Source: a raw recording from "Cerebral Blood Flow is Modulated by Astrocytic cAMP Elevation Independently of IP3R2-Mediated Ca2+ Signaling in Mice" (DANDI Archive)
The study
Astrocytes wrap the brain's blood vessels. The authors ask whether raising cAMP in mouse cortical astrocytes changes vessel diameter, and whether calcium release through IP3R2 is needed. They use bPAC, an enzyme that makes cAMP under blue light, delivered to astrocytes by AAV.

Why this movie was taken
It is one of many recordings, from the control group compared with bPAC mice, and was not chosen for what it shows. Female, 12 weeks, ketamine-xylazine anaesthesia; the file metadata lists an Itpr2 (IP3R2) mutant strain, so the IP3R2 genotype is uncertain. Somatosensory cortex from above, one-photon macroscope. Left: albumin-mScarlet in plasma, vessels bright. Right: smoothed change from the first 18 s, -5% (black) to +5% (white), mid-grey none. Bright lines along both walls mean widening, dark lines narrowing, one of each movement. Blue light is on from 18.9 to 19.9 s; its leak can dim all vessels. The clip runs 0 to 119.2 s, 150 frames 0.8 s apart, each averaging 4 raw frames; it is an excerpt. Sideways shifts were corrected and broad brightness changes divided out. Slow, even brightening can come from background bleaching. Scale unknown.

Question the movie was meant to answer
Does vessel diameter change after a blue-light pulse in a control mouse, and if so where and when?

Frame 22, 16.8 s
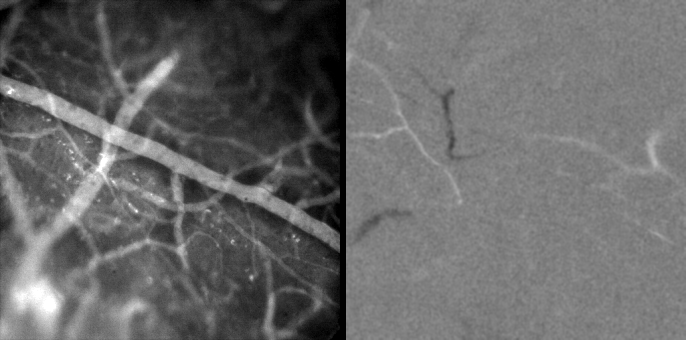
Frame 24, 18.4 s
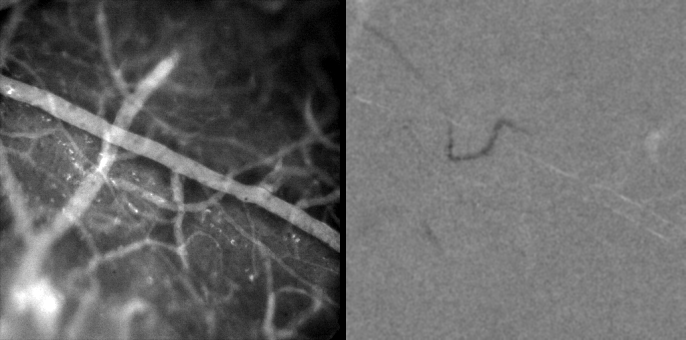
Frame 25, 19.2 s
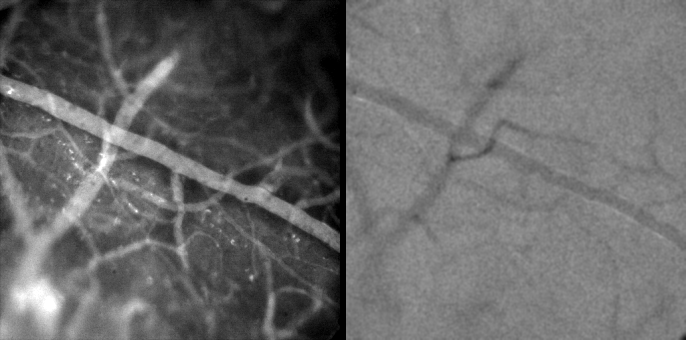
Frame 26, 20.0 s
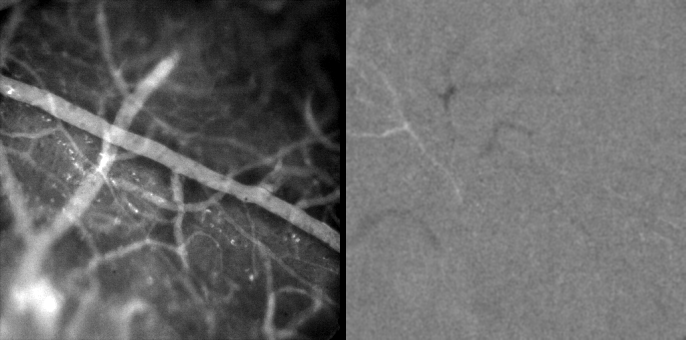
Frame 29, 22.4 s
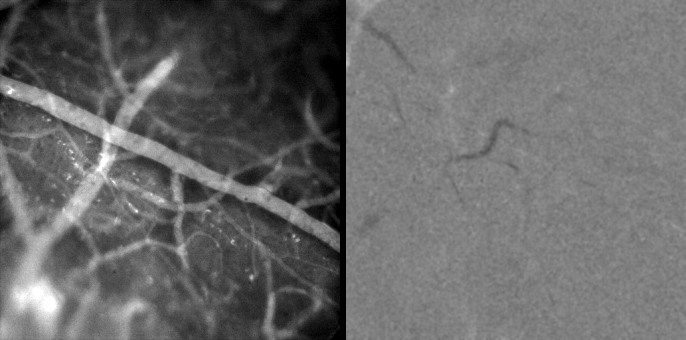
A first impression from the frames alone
Separate fine vessels switch plasma content together, often opposite to the stem or wider limb. Seen: at 16.8 s the fluctuating branch, its side branch and the network across the artery are all bright while the stem is dark. At 36.8, 47.2 and 57.6 s the same vessels are dark together while the wider limb at the junction is bright. At 119.2 s the fluctuating branch is bright and the stem dark again. At 93.6 s part of the stem route and the branch are dark together, so the opposition is not strict. Known: red cells divide unevenly at forks, but that alone gives local contrast between daughters, not synchrony across vessels with no visible connection. Inference: a hidden common feeder, or a systemic rhythm acting on two pathways, may move the network between two distribution states. The opposite signs argue against lamp flicker or breathing brightness.

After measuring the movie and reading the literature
Fine vessels shift plasma content in opposite groups
In one 2-minute recording of a living mouse, fine vessels lying far apart over the brain brightened and dimmed at the same time in two opposite groups (17 of 53 distant vessel pairs opposed, 16 in step); this probably reflects red cells being shared unevenly at unseen forks, but the cause was not tested and the full pattern was not found in five other recordings.

First, what is missing. No depth stack, red-cell velocities, heartbeat or breathing records were available, so cause and connections are untested; and the two-sign pattern appeared in none of five other movies (and a check for movie 198).

In this movie the pattern is clear. Of 53 pairs of vessel segments more than 60 px apart, 16 moved in step and 17 moved oppositely. The fluctuating branch and the connecting branch across the artery rise and fall together (0.64) and the connecting branch opposes the wide limb (-0.73), at zero lag. Without the large early event these are 0.55 and -0.79. At the 12 largest steps of the connecting branch, the limb moved the other way 12 times and the fluctuating branch the same way 11 times.

Several results narrow it. The stem opposes the fine vessels less well, and is unrelated to the limb once the event is removed (0.12); the curved vessel's link with the fluctuating branch weakens to 0.28, p 0.063. Two preferred levels hold for 4 of 13 vessels, not for the connecting or fluctuating branch. So opposed sharing is supported; two states of a whole network are not.

Focus, movement and processing are unlikely sources. Residual shifts are about 0.01 px, well-separated controls do not follow, and changes fill the lumen, though sharpness covaries at 0.39. The opposition survives without surround subtraction (-0.74). Averaging to 0.8 s hides short lags and may alias breathing; the view from above hides connections. Both panels share the same raw frames.

In the stem, boluses travel into the side branch with a one-frame lag, showing that transit is detected where it exists, and the sign reverses sharply where that branch meets the connecting branch. Brightness thus probably reports the plasma-to-cell ratio, an inference. Uneven red-cell division at unseen forks, with shared feeders, would then give both synchrony and opposition. A systemic or arterial rhythm is the main rival: artery width follows weakly (0.29; 0.25, p 0.07 without the event). A dural layer is a guess: signal persists over the artery for the stem and fluctuating branch, but the latter fades at the vein.

Elsewhere, distant in-step pairs occur in three of five movies, often along one tree; distant opposed pairs in 1 of 81. Opposed daughters of a fork are known (PMC6750893). What remains new is the reach across vessels not visibly joined, in one movie; the source paper could not be read.

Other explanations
1. Systemic or arterial rhythm acting on several separate forks at once. For: zero lag over long distance; artery width follows the state, r 0.29, p 0.032. Against: 0.25 (p 0.07) without the event, 0.17 (p 0.44) in the last part; no dominant frequency. About 28%, may combine with the first.
2. Self-sustained two-state network oscillation. For: some vessels bimodal, steps, banded blood apparently at rest at frames 70-75. Against: conn, FB and lower-left vessel not bimodal; 119 s; no loop or velocity. About 8%.
3. Focus or movement. For: sharpness r 0.39. Against: shifts 0.012-0.014 px, four separated control vessels r -0.14 to 0.22 (a fifth, -0.57, overlaps the limb), single-lobed profiles, sign reversals at joins. About 5%.
4. Processing. Surround subtraction did not make it: with none, conn-limb -0.74, FB-conn 0.65. Dividing out broad brightness could not give vessel-sharp opposite signs, but was done before I saw the data. Both panels come from the same raw frames, so the left panel agreeing is not independent data. Averaging 4 raw frames to 0.8 s hides lags below about 0.3-0.4 s and can alias breathing or heartbeat; the projection from above hides connections, so 'separate' means only not visibly joined; the excerpt (raw frames 231-830 of 1600) may have more or less of it than the rest. About 5% that aliasing shapes the pattern.
5. Simple series transit. Against: zero lag, opposite signs. About 2%.
6. Blue-light response. Against: the main event peaks at frames 22-23, before the pulse, and the pattern persists. About 2%.

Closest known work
Nearest, opened in passages: PMC6750893. Same: negatively correlated daughters of a fork from alternating red cells (shown by simulation, with mouse cortical data in the paper), and red-cell distribution fluctuating in time. Differs: single capillary forks and velocities, mostly time-averaged; it says knowledge of temporal fluctuations is limited. Left as new: zero-lag two-sign plasma pattern across vessels not visibly joined, in one movie.
PMC9270315 (opened in passages): theory of self-sustained haematocrit oscillation in a three-node network, citing earlier in vivo and in vitro cases. Same: possible mechanism. Differs: model only.
PMC3938546 (opened in passages): two-photon imaging separates finer dural from cortical vessels in rat. Same: possible layer. Differs: drug effects on diameter.
PMC7571285, PMC6941945 (not opened; abstracts): red-cell phase separation in artificial networks.

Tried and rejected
Claim that all vessels switch between two states: dropped; 4 of 13 bimodal without the event, the connecting branch and FB not. Claim of full signal over the artery as proof of a superficial layer: weakened by the side branch and by FB at the vein. Claim that an opposed pair in 166 repeats the finding: it lies 21 px apart and joins. Earlier statement that 158 was unscored because of movement: now scored by ROI, 0 of 23. Automatic pair counts (a check crashed part way) mix artery walls and filter halos with lumens and were replaced by hand-drawn ROIs. Arterial driver: weak. Flow direction from limb to stem: ambiguous, not claimed. Heartbeat and breathing: no records.

